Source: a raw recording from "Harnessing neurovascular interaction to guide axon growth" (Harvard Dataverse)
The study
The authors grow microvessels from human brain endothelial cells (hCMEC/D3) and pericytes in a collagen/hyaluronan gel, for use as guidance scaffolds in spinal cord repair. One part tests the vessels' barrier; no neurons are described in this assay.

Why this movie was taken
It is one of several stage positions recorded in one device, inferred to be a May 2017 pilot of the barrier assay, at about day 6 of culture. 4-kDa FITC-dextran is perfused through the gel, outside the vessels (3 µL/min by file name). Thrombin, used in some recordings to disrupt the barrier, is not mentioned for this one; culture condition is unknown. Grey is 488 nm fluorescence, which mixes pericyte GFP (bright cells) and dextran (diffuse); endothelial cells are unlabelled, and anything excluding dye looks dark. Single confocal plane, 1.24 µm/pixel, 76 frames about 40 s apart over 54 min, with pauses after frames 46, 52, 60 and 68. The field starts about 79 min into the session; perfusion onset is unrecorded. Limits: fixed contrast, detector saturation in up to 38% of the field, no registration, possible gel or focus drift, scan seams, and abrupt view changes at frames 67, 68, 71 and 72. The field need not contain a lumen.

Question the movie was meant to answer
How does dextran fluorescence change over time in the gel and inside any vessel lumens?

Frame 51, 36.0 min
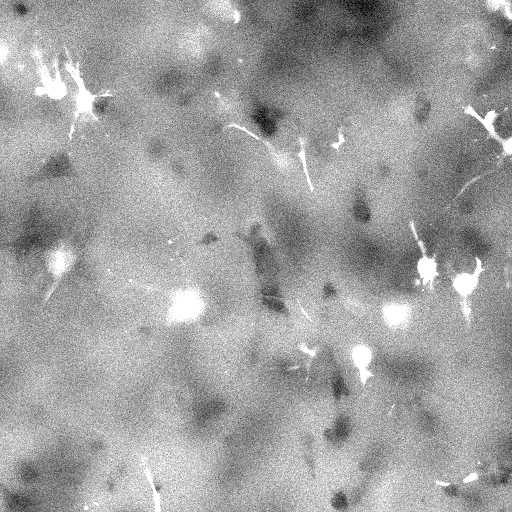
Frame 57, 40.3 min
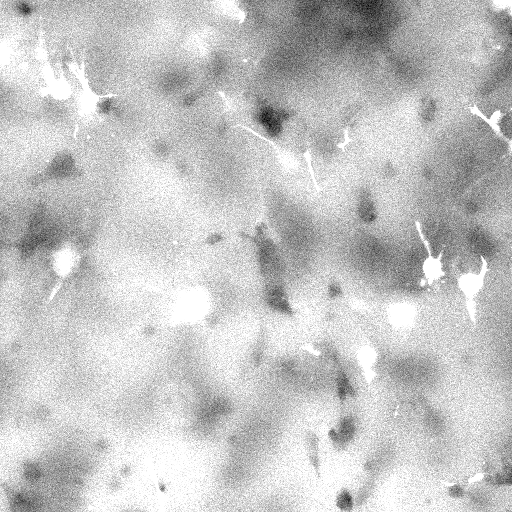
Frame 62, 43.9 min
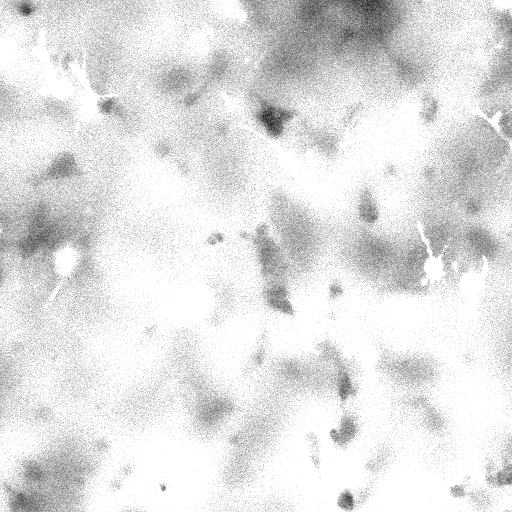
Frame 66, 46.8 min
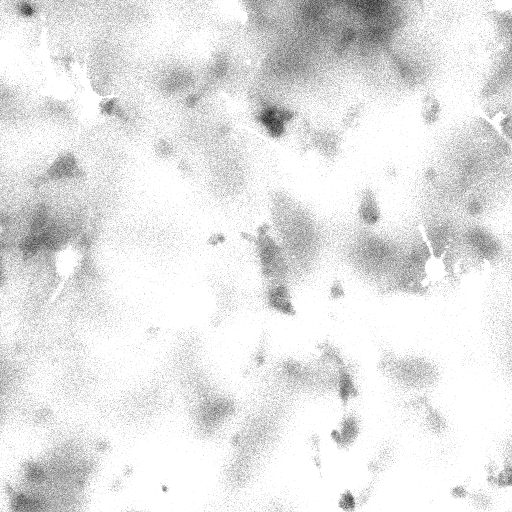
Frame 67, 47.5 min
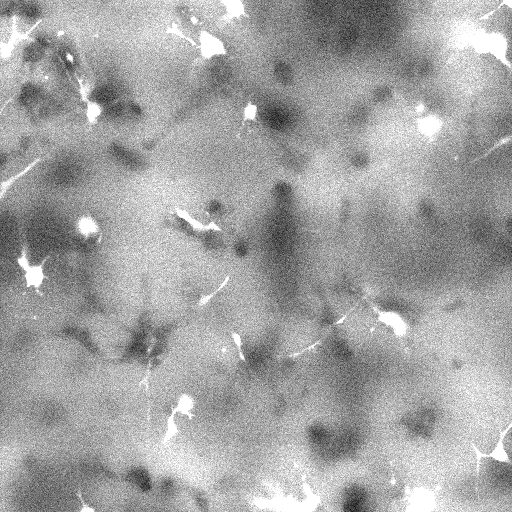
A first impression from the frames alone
The side-to-side dextran gradient reverses during the fast rise. At 0.0 min the left gel is brighter than the right. From about 43.2 min the right-centre and lower-right gel is saturated while much of the far left stays grey, and this persists to 54.0 min. The right seems to overtake the left between 41.0 and 43.2 min. A uniform detector gain or laser step scales all regions and cannot swap their order. The reversal therefore suggests a second supply of dye from another side or depth, or a tilt of the plane through a depth gradient. The notes report the right side catching up but not the reversal.

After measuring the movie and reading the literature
Late dye front swaps which side looks brighter
In this gel the brighter side switches from left to right in 11 of 16 image rows, yet the late surge of dye reached the left first here and in all three other fields checked in the same device, so the switch is not evidence of dye arriving from the right.

What cannot be tested comes first. There is no flat-field image, z-stack or inlet map, so why the right of this field ends brighter is inferred. All four matched fields come from one device and one session, so they count as one flow event.

The swap is seen. On a linear scale the right-to-left ratio rises from 0.70 to 0.90 over the slow first 36 minutes, pauses near 0.88, crosses 1 between frames 60 and 61 and ends at 1.15 or more. It involves 11 of 16 rows; five stay left-bright. The medians are unsaturated at the crossing, though many pixels are clipped. A file join coincides with the crossing, but the ratio was already climbing, and the lower half crosses before the join.

The proposed second supply from the right is not supported. The late rise passes absolute and relative thresholds on the left first in 16 of 16 rows in each of field16, field18, field11 and field07. Time of steepest rise agrees in 61 of 64 rows, with two ties and one exception. A broken-line fit is less clean: 12 of 16 rows in field16, and 3 of 16 in field07, where it probably catches the right side dimming beforehand. A gain or laser step cannot explain onsets up to nine minutes apart between fields.

Two of the three other fields swap in the opposite sense and one does not swap. The sense of a swap therefore does not show where dye enters.

My reading is that the right lags because it fills later, then settles at a higher plateau. The left flattens while the right sits higher. The local pattern is preserved, but that test removed column medians and so does not bear on left against right. The right's faster absolute gain in the slow phase fits a higher plateau but could also mean another source. Supply from depth remains open: lower rows brighten slightly early, and field11 loses pattern correlation late.

All fields shift slightly across the pause before the rise; a disturbance at the pump is plausible but untested.

Field07 adds a note: its first dye came from the right, nearly two hours before the late front came from the left. That is one of two fields with a recorded start.

The passages of the paper read do not discuss this. The nearest work opened, PMC7617951, already treats flow-shaped gradients and optical shadows in gel chips. What remains is a caution against reading side-to-side brightness as dye direction.

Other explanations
1. Second supply entering field16 from the right (first reader): about 8%. For: 11 of 16 rows end right-bright. Against: 0 of 16 rows are right-first by threshold or by steepest rise; 4 of 16 are by broken-line fit.

2. Supply from another depth or a tilted plane through a depth gradient, alone or added to the left front: about 25%. For: lower rows brighten slightly before upper ones (38.1 against 38.4 min), no z record exists, and the other views at frames 67 and 71 are dimmer. Against: the registered fine pattern stays at 0.76-0.92 through field16 and 0.82-0.98 in field18; but it falls to 0.35-0.63 late in field11, so plane stability is not shown there.

3. Detector gain or laser step: about 1%. Median onset differs by up to 9 min between fields on one clock.

4. Saturation as the sole cause: about 2%. Medians cross unclipped.

5. Drift as the sole cause: about 3%. The shift is 5-6 px at the crossing and about 21 px at 54 min, nearly the same in all fields.

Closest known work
Nearest opened: PMC7617951 (passages), advective-diffusive gradients in a collagen gel chip, with flow set by pressure difference and a margin kept from post shadows. Same: flow shapes the gradient, and optical shadows need handling. Differs: designed, stable chemokine gradients; no vessels; no late front. Left as new: only this instance, in which the brighter side swaps while the front keeps one direction.
PMC6379421 (opened): same assay; gel gradient not analysed in passages read.
Abstracts only: PMC5472168 (shading correction), PMC7428233 and PMC6759698, made gradients in hydrogels.

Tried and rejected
- Excerpting and averaging: the files are joined at frames 52/53 and 60/61, and the crossing falls at the second join. R/L is already climbing inside the file before it (0.88 at 40.4, 0.91 at 41.1, 0.97 at 42.4), and the lower half crosses inside that file, so the join did not make it. Quarter medians hide that 5 of 16 rows do not swap. Medians include dye-excluding cells. A single plane cannot show vertical supply.
- Relative onset thresholds can be biased by a brighter starting level; an absolute threshold gave the same order in 16 of 16 rows per field.
- The earlier fraction-of-plateau comparison cannot be used once the right saturates: at 43.6 min left leads in only 10 of 16 rows when clipped tiles are included. In field18 the right leads by this measure early (16 of 16 rows at 0 min).
- Fitted front speeds (1.9-12.8 um/s) are not used as flow velocities.
- Flow stretching the gel: not needed, since all fields shift together.
- Path between fields: not drawn; stage positions unknown.

